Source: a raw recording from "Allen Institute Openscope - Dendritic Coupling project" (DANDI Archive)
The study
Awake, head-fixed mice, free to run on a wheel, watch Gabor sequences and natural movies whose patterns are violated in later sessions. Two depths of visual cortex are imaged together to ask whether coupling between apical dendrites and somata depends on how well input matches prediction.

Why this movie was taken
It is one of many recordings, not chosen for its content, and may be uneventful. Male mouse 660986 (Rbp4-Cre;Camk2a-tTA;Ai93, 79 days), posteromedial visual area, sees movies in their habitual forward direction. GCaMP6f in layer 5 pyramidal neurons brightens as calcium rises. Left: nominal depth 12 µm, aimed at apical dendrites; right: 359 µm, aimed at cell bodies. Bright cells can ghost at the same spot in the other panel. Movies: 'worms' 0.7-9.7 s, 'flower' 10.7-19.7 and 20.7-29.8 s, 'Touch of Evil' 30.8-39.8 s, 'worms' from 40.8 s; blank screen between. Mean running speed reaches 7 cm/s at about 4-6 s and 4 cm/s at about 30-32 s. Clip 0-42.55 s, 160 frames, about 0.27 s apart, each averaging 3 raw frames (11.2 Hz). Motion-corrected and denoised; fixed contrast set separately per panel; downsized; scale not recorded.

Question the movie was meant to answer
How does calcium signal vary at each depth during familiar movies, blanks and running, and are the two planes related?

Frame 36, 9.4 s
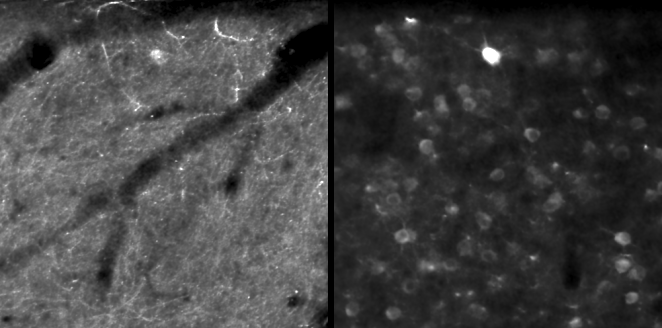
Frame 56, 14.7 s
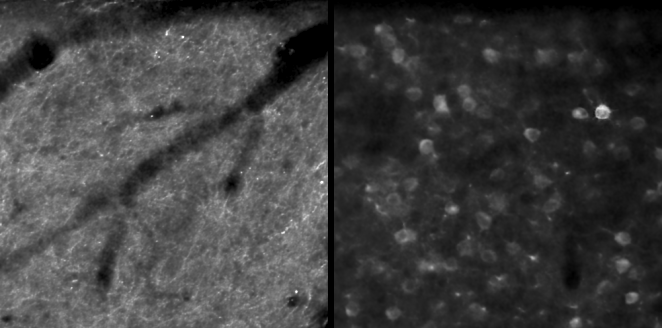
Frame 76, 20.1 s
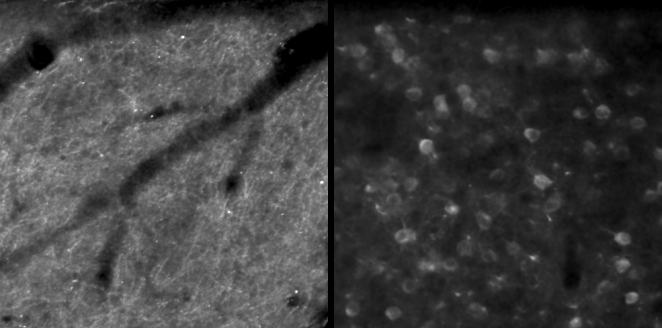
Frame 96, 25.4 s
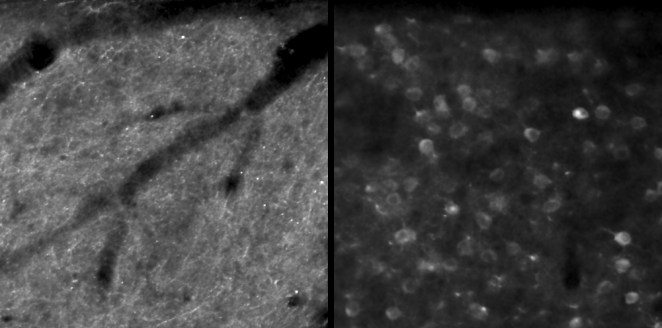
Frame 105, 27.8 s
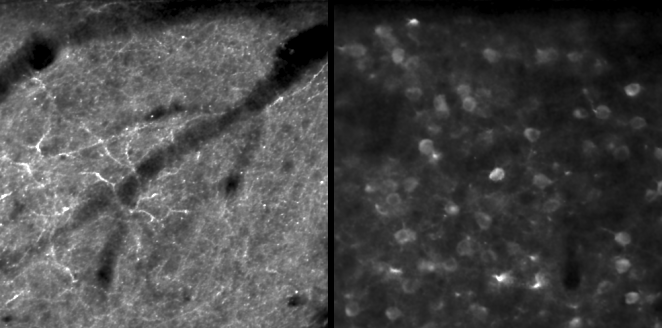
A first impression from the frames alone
One small deep profile repeatedly accompanies the same tuft branches, regardless of which soma is brightest. The notes record joint events at 8.8-9.1, 27.0 and 40.1 s, the last in a blank, while the brightest soma differs or is absent. This fits an apical trunk passing through the deep plane from a deeper layer 5 neuron. It would also warn that pairing tufts with conspicuous somata by coincidence can pick the wrong cell. The trunk identity is inferred, since no connection is seen.

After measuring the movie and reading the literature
A deep spot predicts one surface dendrite tree
A tiny spot in the deep image plane of one mouse flashed together with the same surface branches in 8 of 9 events over three short clips spanning 12 days, as expected if it is the main dendrite of a nerve cell whose body lies outside the imaged plane, although no physical connection was traced.

The deciding test, tracing in a z-stack, is not available, so what follows is identity inferred from activity for one profile in one mouse.

In the main movie a point-like profile near the right edge of the deep plane is active three times in 42.5 s, at 8.8, 27.0 and 40.1 s, the last in the blank. It is about 3 px across, against 12-19 px for somata. In 3 of 3 events the same superficial segments beside the main vessel light up, as the first reader said. Pixels active in all three number 553; nulls reach at most 77. A mask from two events finds the third every time. The profile ranks first of 158 deep structures in following the branches, even without the largest event. The conspicuous somata change between events, so pairing this tuft with the brightest soma would have chosen the wrong cell. Crosstalk is excluded by the lateral offset.

Other sessions are the independent test. On day 80 the registered day-79 mask rises in 4 of 4 profile peaks (two about 1 s apart), against displaced masks and all other frames; the profile ranks first of 172. A blind search finds it 1-2 px from its predicted place. Day 91 is weaker: 1 of 2 events, at the last frame. The event at 23.8-24.4 s has almost no branch signal, the profile ranks only third of 151, and a blind search picks a soma instead, since other tufts cross the mask at 32.6 s. Overall 8 of 9 events are paired.

The best reading is a neuron whose apical trunk crosses the deep plane, with the soma outside it and probably deeper. Joint activity, recurrence and point-like shape at three nominal depths are seen; trunk identity, soma depth and mechanism are not. Blur around the profile does not locate the soma. The tuft is proportionately weaker in small events (0.13-0.16, and 0.04 for the miss, against 0.19-0.25), but event size and day are confounded. Averaging three raw frames hides timing, and with denoising may erase weak tuft signals; it would not be expected to create a pairing of displaced places. Short excerpts limit the count.

This is ordinary biology. In traced V1 layer 5 neurons trunk and tuft are highly correlated and small proximal events are often lost distally (PMC6974354). Activity grouping of subcellular ROIs is established (PMC12121936), and an earlier OpenScope paper suspected dendrites traversing its planes (PMC10192216). No paper for this dataset was found. The value is practical.

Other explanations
1. Coincidence in shared activity (about 0.03). For: event 1 follows running and recruits many tufts. Against: spatial and time nulls, leave-one-out, rank 1 of 158 and 1 of 172 with the largest event removed.
2. Two different but tightly synchronous neurons (about 0.08). For: no link seen; day 91 has one unpaired event and ranks 3 of 151. Against: no other deep ROI behaves so on days 79 and 80 and the pairing recurs.
3. Crosstalk, motion or processing (about 0.01). Against: branches lie elsewhere in xy with no superficial signal at the profile's position; denoising or averaging cannot be expected to create a fixed pairing of displaced places in separately processed planes and sessions.
4. Given one neuron, the profile is a basal or oblique dendrite or axon, perhaps of a soma beyond the right edge (about 0.1). For: it is about 16 px from the edge. Against: compact, not elongated, within 1-2 px of its registered place in three sessions.
5. Tip of a soma just above or below the plane (about 0.05). Against: 3 px wide at nominal depths 16-18 um apart; weakened because true depth is uncertain (mean-image correlation with the main plane 0.80 and 0.77).

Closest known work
Nearest: PMC6974354 (opened, passages). Layer 5 soma, trunk and tuft imaged semi-simultaneously in identified V1 neurons, with z-stacks for reconstruction; tuft branches correlate at r 0.92, compartments are highly coupled, and small proximal events are often lost distally. Same: trunk and tuft fire together, weaker distal signal in small events. Differs: area PM, dense labelling, planes about 330-350 um apart, identity inferred from activity, recurrence over days. Left as new: only that one unseen-soma profile can be paired with its presumed tuft by activity in three sessions of this dataset.
Beaulieu-Laroche et al. 2019 (not opened; known as cited in PMC6974354): high soma-trunk correlation in V1.
PMC12121936 (opened, passages): groups subcellular ROIs of one neuron by activity and warns that ungrouped ROIs are over-represented; same logic, within an imaging plane in the passages read.
PMC10192216 (opened, one passage): vertically traversing dendrites; no pairing with a tuft in that passage.
PMC10860604 (opened, one passage): soma and dendrite populations, not the same neurons.
PMC11677229 (not opened; abstract only): longitudinal tracking of tuft-wide events.

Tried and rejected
The whole-trace correlation map was not significant against circular shifts, because event 1 recruits many tufts; replaced by all-events pixels, leave-one-out, and fixed-mask nulls on other days.
The all-events pixel count applied to every deep ROI put the profile first in the main movie (563 px, next 156), but on day 80 dense shared activity gave large masks for somata (up to 570 px), so that count alone is not specific.
Day 91 blind search: the best deep pixel was (309,116), r 0.56, a soma, not the profile.
Halo as evidence for a soma just below: no consistent trend with depth.
The 20 px area for soma (220,166) came from a measurement off the cell's centre and was ignored.
Which compartment leads was not resolvable at 0.27 s per frame. Sharing of the pattern by other small profiles was not established.

